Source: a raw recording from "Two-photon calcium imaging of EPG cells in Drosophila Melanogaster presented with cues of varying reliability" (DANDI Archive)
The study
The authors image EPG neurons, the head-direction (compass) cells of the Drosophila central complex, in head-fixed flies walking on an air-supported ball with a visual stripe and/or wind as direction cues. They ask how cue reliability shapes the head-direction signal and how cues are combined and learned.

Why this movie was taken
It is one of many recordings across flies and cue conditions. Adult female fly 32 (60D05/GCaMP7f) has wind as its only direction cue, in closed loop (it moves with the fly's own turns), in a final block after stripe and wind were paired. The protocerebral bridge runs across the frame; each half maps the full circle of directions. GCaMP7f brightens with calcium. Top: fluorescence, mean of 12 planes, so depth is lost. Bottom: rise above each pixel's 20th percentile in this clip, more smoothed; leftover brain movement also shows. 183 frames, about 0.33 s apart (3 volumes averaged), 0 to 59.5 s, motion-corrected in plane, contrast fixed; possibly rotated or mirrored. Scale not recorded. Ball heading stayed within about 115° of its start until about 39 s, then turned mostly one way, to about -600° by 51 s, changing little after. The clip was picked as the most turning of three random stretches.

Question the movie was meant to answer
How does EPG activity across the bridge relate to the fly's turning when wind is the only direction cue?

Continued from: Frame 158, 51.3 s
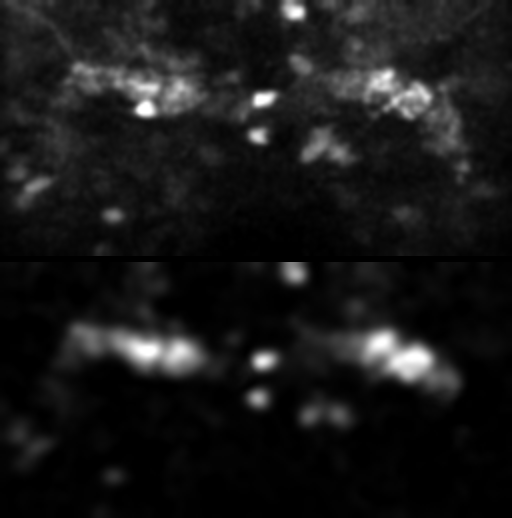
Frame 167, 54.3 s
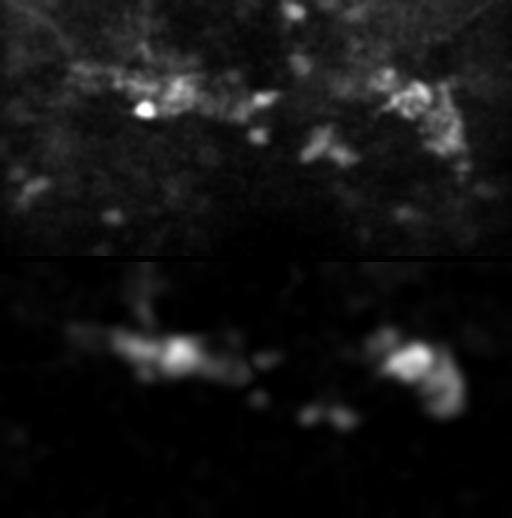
The EPG bump rocks back and then moves forward past its previous position, although the sustained turn has ended. It nearly holds until 52.3 s, then slips back by up to a patch by 53.0 s: peak calcium in the second half moves inward and its outer front falls silent, while the first half's copy spreads outward. It recovers by 53.3 s and keeps going. By 54.3 s the second half's outer end is active, the first half's copy extends faintly to the midline, and the trailing EPGs in both halves have dimmed.

Heading eased back by about 10° at 52.5 s and then moved on by about 30° by 54.0 s, so small left-right turns probably explain much of this, though the bump's backward slip is larger than the heading shows. The net gain of roughly one patch exceeds the fly's net turn of about 25°, so the compass also closes its remaining gap. It now shows the pattern of about 21.6 s, when the fly faced nearly the same direction, so no lasting under-rotation is left. Delayed calcium or correction by wind could have closed the gap.

The midline soma pair fades through the slip, with only a brief rise in its upper member, as does the soma farther above, so their calcium barely follows such reversals. The two below the second half stay active, as they did near this position on the first lap.

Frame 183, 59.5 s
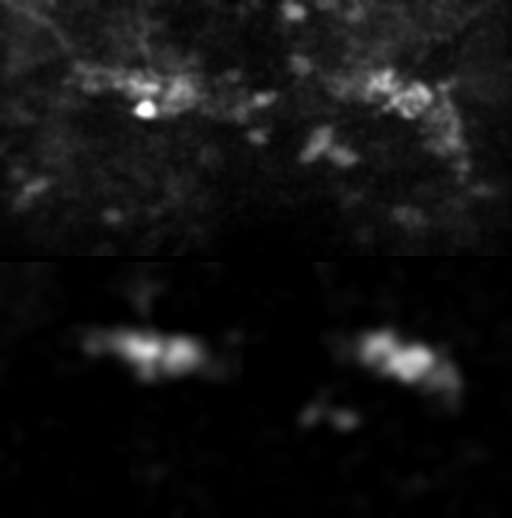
The EPG bump edges forward, then slips back by about a patch, so the compass hovers near one heading now that sustained turning has ended. By 55.2 s calcium in the second half grows at its outer end, and by 55.9 s that end rivals the former peak as both copies dim. Activity then returns to the middle patch by 56.9 s. The main reversal comes between 57.9 and 58.5 s: the patch toward the midline switches on and the outer end fades, while the first half's copy spreads outward and loses its midline tail. Small turns probably drive this, since heading peaked near -632° at 55.5 s and came back to -597° by 58.5 s, a return of about 35°.

The midline somata reach baseline by about 56 s; the two below the second half stay active.

Across the clip, with wind as the only direction cue, the bump's travel closely matched the ball: its early swings, its pause, more than one lap, then small movements. At 59.5 s it shows the same pattern as at 42.5 s, and the fly faces the same direction to within about 10° after one more full turn. The compass thus kept its register with heading, but this cannot separate wind anchoring from accurate self-motion input.

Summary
EPG compass cells hold the fly's heading as one activity bump, copied in each half of the protocerebral bridge. In other work, turning-tuned PEN neurons pull the bump along (PMC5440168), broad inhibition keeps it single, and sensory cues anchor it. Here the copies moved together throughout, leaving one edge of a half and re-entering at the other. From 0 to about 38 s, the bump swung back and forth across the wrap point (6.9, 10.8, 25.8, 32.7 s), with small rocking around 15 to 23 s, mostly in step with the fly's turns. Between 37.9 and 38.9 s it jumped forward, then advanced mostly one way: it paused with the fly at 42.5 to 44.1 s, completed a lap by about 49.7 s, and moved fastest at 50.3 to 51.0 s. As it moved, new EPGs activated ahead while those behind fell silent, probably through turning drive and inhibition. From 51.3 to 59.5 s it rocked by about a patch around one position.

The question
Largely answered for this clip. EPG activity follows turning closely when wind is the only direction cue. Bump and ball agree in direction and size (correlation 0.95 before 38 s; about 0.9° of bump travel per degree of ball during the sustained turn), and their changes over each 1.5 s also correlate (0.94, against at most 0.23 when the two records are shifted out of step). The mapping is kept: the bump pattern at 59.5 s repeats that of 42.5 s, one full turn later, at nearly the same heading. Exceptions are the creep near 15 s, the late jump at 38 s and some brief moves between heading readings. The clip does not show that wind anchors the bump, because wind and self-motion changed together and there is no no-wind comparison. Another clip of this fly with stripe and wind together shows similar overall tracking.

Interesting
1. Several somata brighten at repeatable bump positions but with different delays. The midline pair is bright near 7, 40 and 50 s, with the bump in similar positions, and at baseline by 20 and 56 s. Two below the second half are active near 43, 53 and 59 s. They may be EPGs with different tuning and slower somatic calcium. Fairly confident of the preference, less of their identity; test by tracing neurites and fitting tuning and lag.

2. The compass trails the fly during the fastest turning but does not lose count. It was about 40 to 60° behind at 49 to 50.7 s, 35° at 51.3 s, and back in register by about 54 s. Slow calcium and network delay, brief under-rotation, or late correction by wind could explain this. Moderate confidence, since heading is read every 1.5 s; test with faster heading data and by removing or abruptly shifting the wind after a turn.

3. The two copies differ in strength by position, not by turning. The second half's is about 1.9 times the first's at both 10.8 and 22.9 s, and the first half's is stronger at 0, 31 and 49 s. Position alone explains most of the variation in this ratio, and what remains is unrelated to bump velocity. Uneven reporter expression or imaging depth along the bridge is the likeliest cause; normalize with a calcium-insensitive marker before reading left-right differences as turning drive.

